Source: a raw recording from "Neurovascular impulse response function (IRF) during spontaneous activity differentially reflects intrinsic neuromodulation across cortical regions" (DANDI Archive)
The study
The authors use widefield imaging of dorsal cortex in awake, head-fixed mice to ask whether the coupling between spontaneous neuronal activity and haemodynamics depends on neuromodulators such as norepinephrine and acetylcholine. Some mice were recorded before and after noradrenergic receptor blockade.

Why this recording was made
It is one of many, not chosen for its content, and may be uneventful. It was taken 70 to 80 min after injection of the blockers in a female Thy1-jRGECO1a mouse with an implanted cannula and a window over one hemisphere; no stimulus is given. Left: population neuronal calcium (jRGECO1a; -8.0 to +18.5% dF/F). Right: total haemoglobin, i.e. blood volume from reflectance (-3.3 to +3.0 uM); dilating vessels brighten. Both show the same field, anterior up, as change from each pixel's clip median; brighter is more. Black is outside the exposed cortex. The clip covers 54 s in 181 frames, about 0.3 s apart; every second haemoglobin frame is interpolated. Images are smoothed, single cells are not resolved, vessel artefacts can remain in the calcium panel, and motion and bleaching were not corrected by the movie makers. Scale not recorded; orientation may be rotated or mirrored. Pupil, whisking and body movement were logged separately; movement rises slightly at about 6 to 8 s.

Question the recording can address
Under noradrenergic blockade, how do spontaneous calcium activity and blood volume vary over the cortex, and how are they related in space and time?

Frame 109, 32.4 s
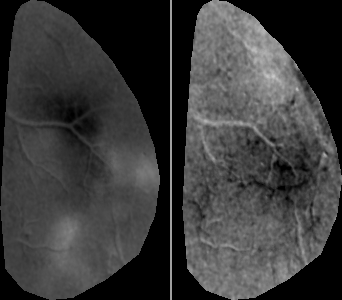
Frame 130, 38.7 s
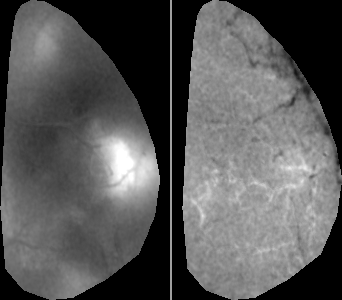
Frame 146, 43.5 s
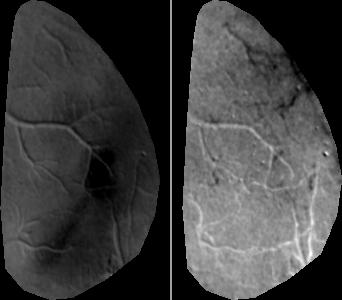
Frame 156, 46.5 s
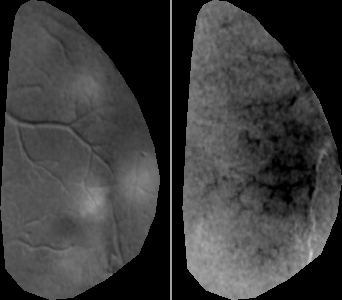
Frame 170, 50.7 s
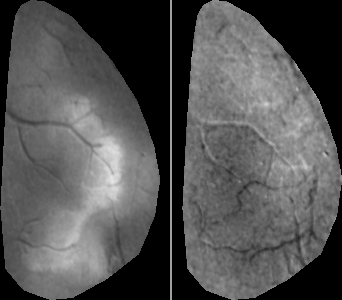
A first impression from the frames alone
Neighbouring arteries stay constricted and dilated at the same time for several seconds. Seen: central arteries are dark at 33.9-35.4 s; as they relax, anterolateral branches become dark (36.9 s), and at 38.7-41.4 s dark anterolateral branches lie a short way from bright lateral and central ones. Anterolateral arteries remain dark until the central ones darken again (44.7-47.7 s). This holds when paired shift edges are weak. Inference: a common systemic pressure or arousal drive alone cannot produce opposite signs; separate arterial territories out of phase, a vasomotion wave, or redistributed flow could. The notes report the opposition, but a central-to-anterolateral passage of constriction and a sharp territorial border would be additional.

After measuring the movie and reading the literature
Nearby brain artery regions briefly move oppositely
In one quiet, drug-treated mouse, surface arteries at the front outer edge of the cortex looked narrowed for about five seconds while those behind them looked widened; nerve-cell activity recorded at the same time did not predict this episode, and its cause is untested.

What speaks against the finding comes first. At artery level the long opposition is seen in one of four blockade movies. The other movie of this mouse under blockade shows anterolateral and central arteries moving together (r 0.92), and two movies of a second mouse show only runs near 2 s. A dark window rim follows the anterolateral arteries (r 0.81-0.95), and the effect weakens inward. Diameter was not measured: 'constricted' is inferred from haemoglobin.

What is seen is nevertheless clear. From 34.5 to 42.3 s the central loop gains 4.9 uM while the two anterolateral arteries lose 1.7 and 0.6 uM. The change has the shape of vessels, roughly 0.7-1.2 uM from adjacent tissue with noise below 0.1 uM, and survives two ways of removing motion and a mask away from the edge. I therefore confirm the observation, allowing a rim contribution.

The first reader's two additions are not supported. One anterolateral artery is already dark when the central ones are, and the next constriction travels the other way, from anterolateral at 39.6 s to central at 43.8 s and posterior at 45.9 s. The border is graded over 56 px. Nor does opposition exclude a common drive, because unequal delays would suffice.

At the coarser scale of regions, an anterolateral band opposes posteromedial cortex in all four blockade movies. A similar axis accounts for 13% of variance in a resting mouse and is mirror-symmetric across hemispheres, although opposition there is rare. Same-mouse baseline shows none at the fixed threshold but is within the blockade range when scaled. A drug effect cannot be judged.

Cause is untested. Calcium predicts the opposition maps above time-shifted chance in three of three other blockade movies at the floor of the test, though only 4 of 13 single events reach it; it does not in the flagged movie (p 0.45) or at baseline (p 0.73), and the flagged event itself gives r -0.19. A shared filter predicts the wrong sign. Regional neuronal drive remains the leading account, and territorial vasomotion remains open. A failed linear prediction in 54 s cannot separate them.

The nearest opened paper, PMC12361817, already says that neighbouring arterioles can oscillate independently, so this is a new case of a known kind. Two primary papers and the source paper could not be read. If the authors removed a global signal beforehand, opposite signs could be enlarged; this could not be checked. Two-photon diameter and red-cell speed in both territories, with blood pressure and sleep state, would decide.

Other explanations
1. Vasomotion differing between arterial territories, partly independent of local calcium: about 30% as main cause of this episode. For: wrong-sign and chance-level calcium prediction, dilation starting before the calcium burst. Against: a null for a linear model in 54 s is weak evidence; excitatory population calcium is not all neural drive; arteries were not traced to parents, so 'territory' is inferred.
2. Rim tilt, focus or edge drift as main cause: about 15%. For: rim r 0.81-0.95, decay inward, tissue effect gone after rim regression. Against: vessel-shaped contrast; vessel opposition in a mask >12 px inside the window. Not separable if arterial trunks run along the rim.
3. One travelling constriction, central to anterolateral: about 5%. Against: AL lower already dark, next constriction reversed, AL-central correlation peaks at zero lag (r 0.37).
4. Flow redistribution: untestable here.
5. A common systemic drive with the same sign and timing everywhere is rejected; unequal delays to a common drive are not. Pupil, whisking and movement are nearly flat.
6. Residual haemoglobin in calcium may bias the calcium comparison but cannot create the blood-volume opposition.

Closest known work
Nearest opened: PMC12361817 (passages read), awake-mouse laser-speckle vasomotion. Its introduction says neighbouring arterioles may oscillate independently or carry waves in opposite directions, citing Broggini 2024. Same: phase disagreement of nearby arteries in awake mice. Left as new: simultaneous cortex-wide calcium, noradrenergic blockade, and one opposed episode calcium did not predict.
PMC6099526 (passages read): human cortex, regional slow oscillations with phase variation of seconds, little total-haemoglobin change.
PMC12159494 (passages read): travelling blood-volume waves near 0.1 Hz in inflamed rat cortex.
PMC7758068 (passages read): larger blood-volume oscillations when head-fixed mice fall asleep; opposed territories not found in the passages read.
PMC9941497 (passages read): large slow arterial oscillations in NREM; leaves open whether they are synchronous along the tree.
PMC10423917 (passages read): haemodynamic and neural oscillation frequencies can differ after L-NAME.
PMC11257831 (Broggini 2024) and PMC10581232 (Munting 2023): tried, not available; known only through PMC12361817.

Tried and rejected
Motion: regressed two ways, opposition remains; the zero correlation with the motion mode is built in by regression and not counted. Sharp border and central-to-AL wave: not supported. Drug-specific: not shown. My earlier statement that calcium usually explains opposition was narrowed after the null test: above chance at movie level in 3 of 3 other blockade movies, not in the flagged movie or baseline. AL-minus-central calcium difference against HbT difference beats its null in 2 of 5 movies (301 baseline, 307 30-40 min), and in rec_16137808 it does not (r 0.18, below the null median 0.32). Per-pixel filters fit the episode (r 0.86) only in-sample with 44 taps. My earlier statement that the other blockade movies of both mice repeat the finding holds for regions, not arteries.
Processing: each pixel's clip median is subtracted, which sets where 'dark' begins but not the direction of change. Every second HbT frame is interpolated (0.6 s true sampling) and smoothing is 0.8-1.5 px, plus 3-5 px of mine for maps; these blur the border and cannot make 5 s of opposition. A 54 s excerpt holds few cycles, so phase and period are poorly determined. The authors' earlier processing was not seen; if it removed a global signal, it could create or enlarge opposite signs, though not its vessel shape alone. This is untested.
Needed and impossible here: arterial diameter, red-cell speed, pressure, sleep state, tracing to parent arteries, longer recordings.

